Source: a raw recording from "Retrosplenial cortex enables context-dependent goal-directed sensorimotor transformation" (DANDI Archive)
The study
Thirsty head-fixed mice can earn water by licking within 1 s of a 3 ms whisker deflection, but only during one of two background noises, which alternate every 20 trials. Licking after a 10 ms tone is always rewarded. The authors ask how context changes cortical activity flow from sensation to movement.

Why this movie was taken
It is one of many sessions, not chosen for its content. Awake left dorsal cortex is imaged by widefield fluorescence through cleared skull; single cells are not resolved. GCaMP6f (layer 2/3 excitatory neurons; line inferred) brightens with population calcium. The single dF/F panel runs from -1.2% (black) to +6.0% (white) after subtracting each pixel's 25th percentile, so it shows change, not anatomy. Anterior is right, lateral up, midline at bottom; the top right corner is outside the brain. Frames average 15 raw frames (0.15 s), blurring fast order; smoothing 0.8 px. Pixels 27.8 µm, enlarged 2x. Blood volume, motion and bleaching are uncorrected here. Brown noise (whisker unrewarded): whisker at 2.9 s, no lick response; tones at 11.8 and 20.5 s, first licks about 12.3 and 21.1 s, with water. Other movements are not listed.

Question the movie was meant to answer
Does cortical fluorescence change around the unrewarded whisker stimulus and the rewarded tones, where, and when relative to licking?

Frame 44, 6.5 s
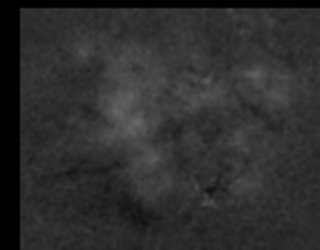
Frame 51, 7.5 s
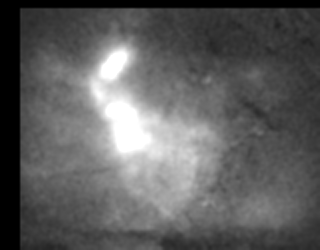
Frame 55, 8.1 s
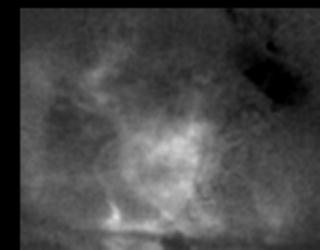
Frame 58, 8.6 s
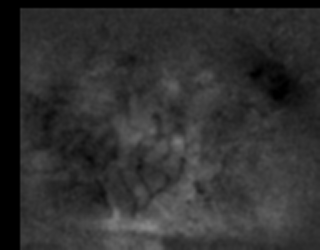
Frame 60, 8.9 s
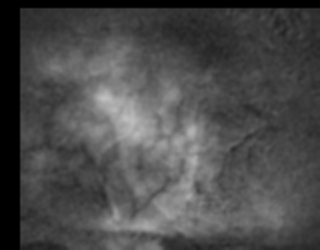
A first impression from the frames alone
Unprompted giant discharge starts in barrel and secondary somatosensory cortex, then fills limb and trunk cortex. Seen: with no listed stimulus or lick, barrel cortex and a separate lateral strip exceed the +6% ceiling at 7.5 s. By 7.7 s they form one continuous sharp-edged band reaching limb cortex, and a second lateral-to-medial event peaks at about 9.2 s. Established: some GCaMP6 lines show large, brief aberrant events (PMC5604087). Inference: recurrent spread, whisking followed by limb movement, or an interictal-like event could each explain it. If aberrant, it would contaminate averages built from this mouse's sessions.

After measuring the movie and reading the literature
One outsized unprompted burst in whisker-touch cortex
In one mouse, with no logged stimulus, the whisker-touch areas once lit up far more strongly than elsewhere in six half-minute clips, just before a lick-like movement artefact; an unrecorded movement or touch is the likeliest but untested cause.

What cannot be tested comes first: the clip has no whisker, face or limb video and no LFP, and the burst is clipped at +6%, so cause and true size are open.

The burst is real, and of this strength it occurs once in six movies (five mice). Between a whisker deflection at 2.9 s and a tone at 11.8 s, two foci at the supplied whisker S1 and S2 positions exceed the ceiling at 7.5 s. By 7.65 s they join limb cortex; S1/S2 then fade while limb stays bright. Limb and trunk sites rise with the first frames, so this is joint activation dominated first by whisker areas, not a resolved wave. The sharp edge is partly clipping, but the narrow S2 strip is genuine.

Two findings favour an ordinary cause. A movement artefact (dark skull patch, bright midline vessels), the same as around both tone-triggered licks, begins at 7.65 s. The early map also resembles the activation around the logged whisker deflection (high-passed r 0.78), and a weaker version appears unprompted in one of five other movies, from the same mouse.

Several findings speak against it. The cortex rises one or two frames before the artefact. Only one of five large S1 peaks before 10 s has an artefact. The two tone licks raised S1 and S2 by only 1.7 and 0.9, against 5.2 and 5.4 here, so licking itself is not the cause. S1 peaks are graded, but the S2 strip stands out: contrast 3.80 against at most 1.11 elsewhere in the clip and 1.42 in other movies. The artefact detector also misses some logged licks, so its absence is weak evidence either way.

I still favour unlogged movement or whisker touch, then a lick-like movement (about 65%). A self-generated burst (17%) or interictal-like event (14%) remains. Published aberrant GCaMP6 events exceed 10% and recur as a separate class; one clipped event can neither meet nor fail that. Nothing here concerns the mouse line.

Processing: averaging 15 frames blurs order and could make sequential foci look simultaneous; linear scaling and clipping make the border and plateau; baseline subtraction shifts levels, not the rise. None creates two foci at S1 and S2, and GFP shows no strip (0.46), in one control clip. The excerpt hides how often this recurs in the session. Blood and motion were uncorrected and shape the later frames.

The source passages I read report evoked, averaged S1/S2 activity, not unprompted bursts. Nearest work opened is PMC7026117, spontaneous sensory-like motifs. What is new is one outsized example.

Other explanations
1) Self-generated sensory-like burst, perhaps leading to the movement: about 17%. For: brain signal leads; no trigger logged; four of five run peaks lack the artefact. Against: spontaneous matches in PMC7026117 had lower peaks than evoked ones; this one is larger. 2) Interictal-like event of a GCaMP6 line: about 14%. For: outlying S2 strip, fast, large, anterolateral, followed by dark vessels. Against: PMC5604087 events exceed 10% dF/F, are stereotyped and recur as a separate prominence/width cluster (23552-offset passage); one event cannot form a cluster, S1 is graded, half-width 0.6 s. Clipping hides whether it passed 10%. Its survey tables do not list Rasgrf2-dCre x Ai148. 3) Motion, light or blood as main source: about 4%. Against: rise precedes artefact; foci match S1/S2; GFP shows no strip (0.46). They do explain the midline glow, dark front patch and probably the later dark vessels.

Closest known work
Nearest: PMC7026117 (opened passages): spontaneous whisker and limb motifs resembling evoked maps; differs in voltage dye, mostly anaesthetised mice, lower peaks than evoked. PMC5604087 (opened): large widefield events in some GCaMP6 lines; differs in >10% amplitude, recurring stereotyped class, other lines. PMC13313688 (opened): same dataset, stimulus-averaged S1/S2 responses. PMC7332290 (opened passages): GCaMP maps correlated with tongue, whisker and hindlimb movement. PMC6565743 (opened passages): running with whisking raises barrel layer 2/3 activity; whisking alone weak. PMC6768091 could not be opened. Left as new: one outsized S1/S2 burst with limb involvement in one mouse, cause unknown.

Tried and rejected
Splice or duplicates: none. Sharp physical border: edges graded where unsaturated. S1-then-S2-then-limb wave: not resolvable. Licking as the sole cause: rejected, two tone licks gave far smaller S1/S2 rises. My earlier claim that the burst lies on a continuum with ordinary events: kept for S1, withdrawn for S2. Artefact detector: found both tone licks in this clip and 2 of 2 lick times with tone in RD052, 1 of 1 in RD055 b, but flagged none in RD039 or RD054 despite logged licks and missed RD052's 3.3 s lick, so absence of artefact does not prove stillness. A check's patch half-time (7.23 s) assumed a rise and was discarded. A check scale may be off twofold; no millimetre widths claimed.

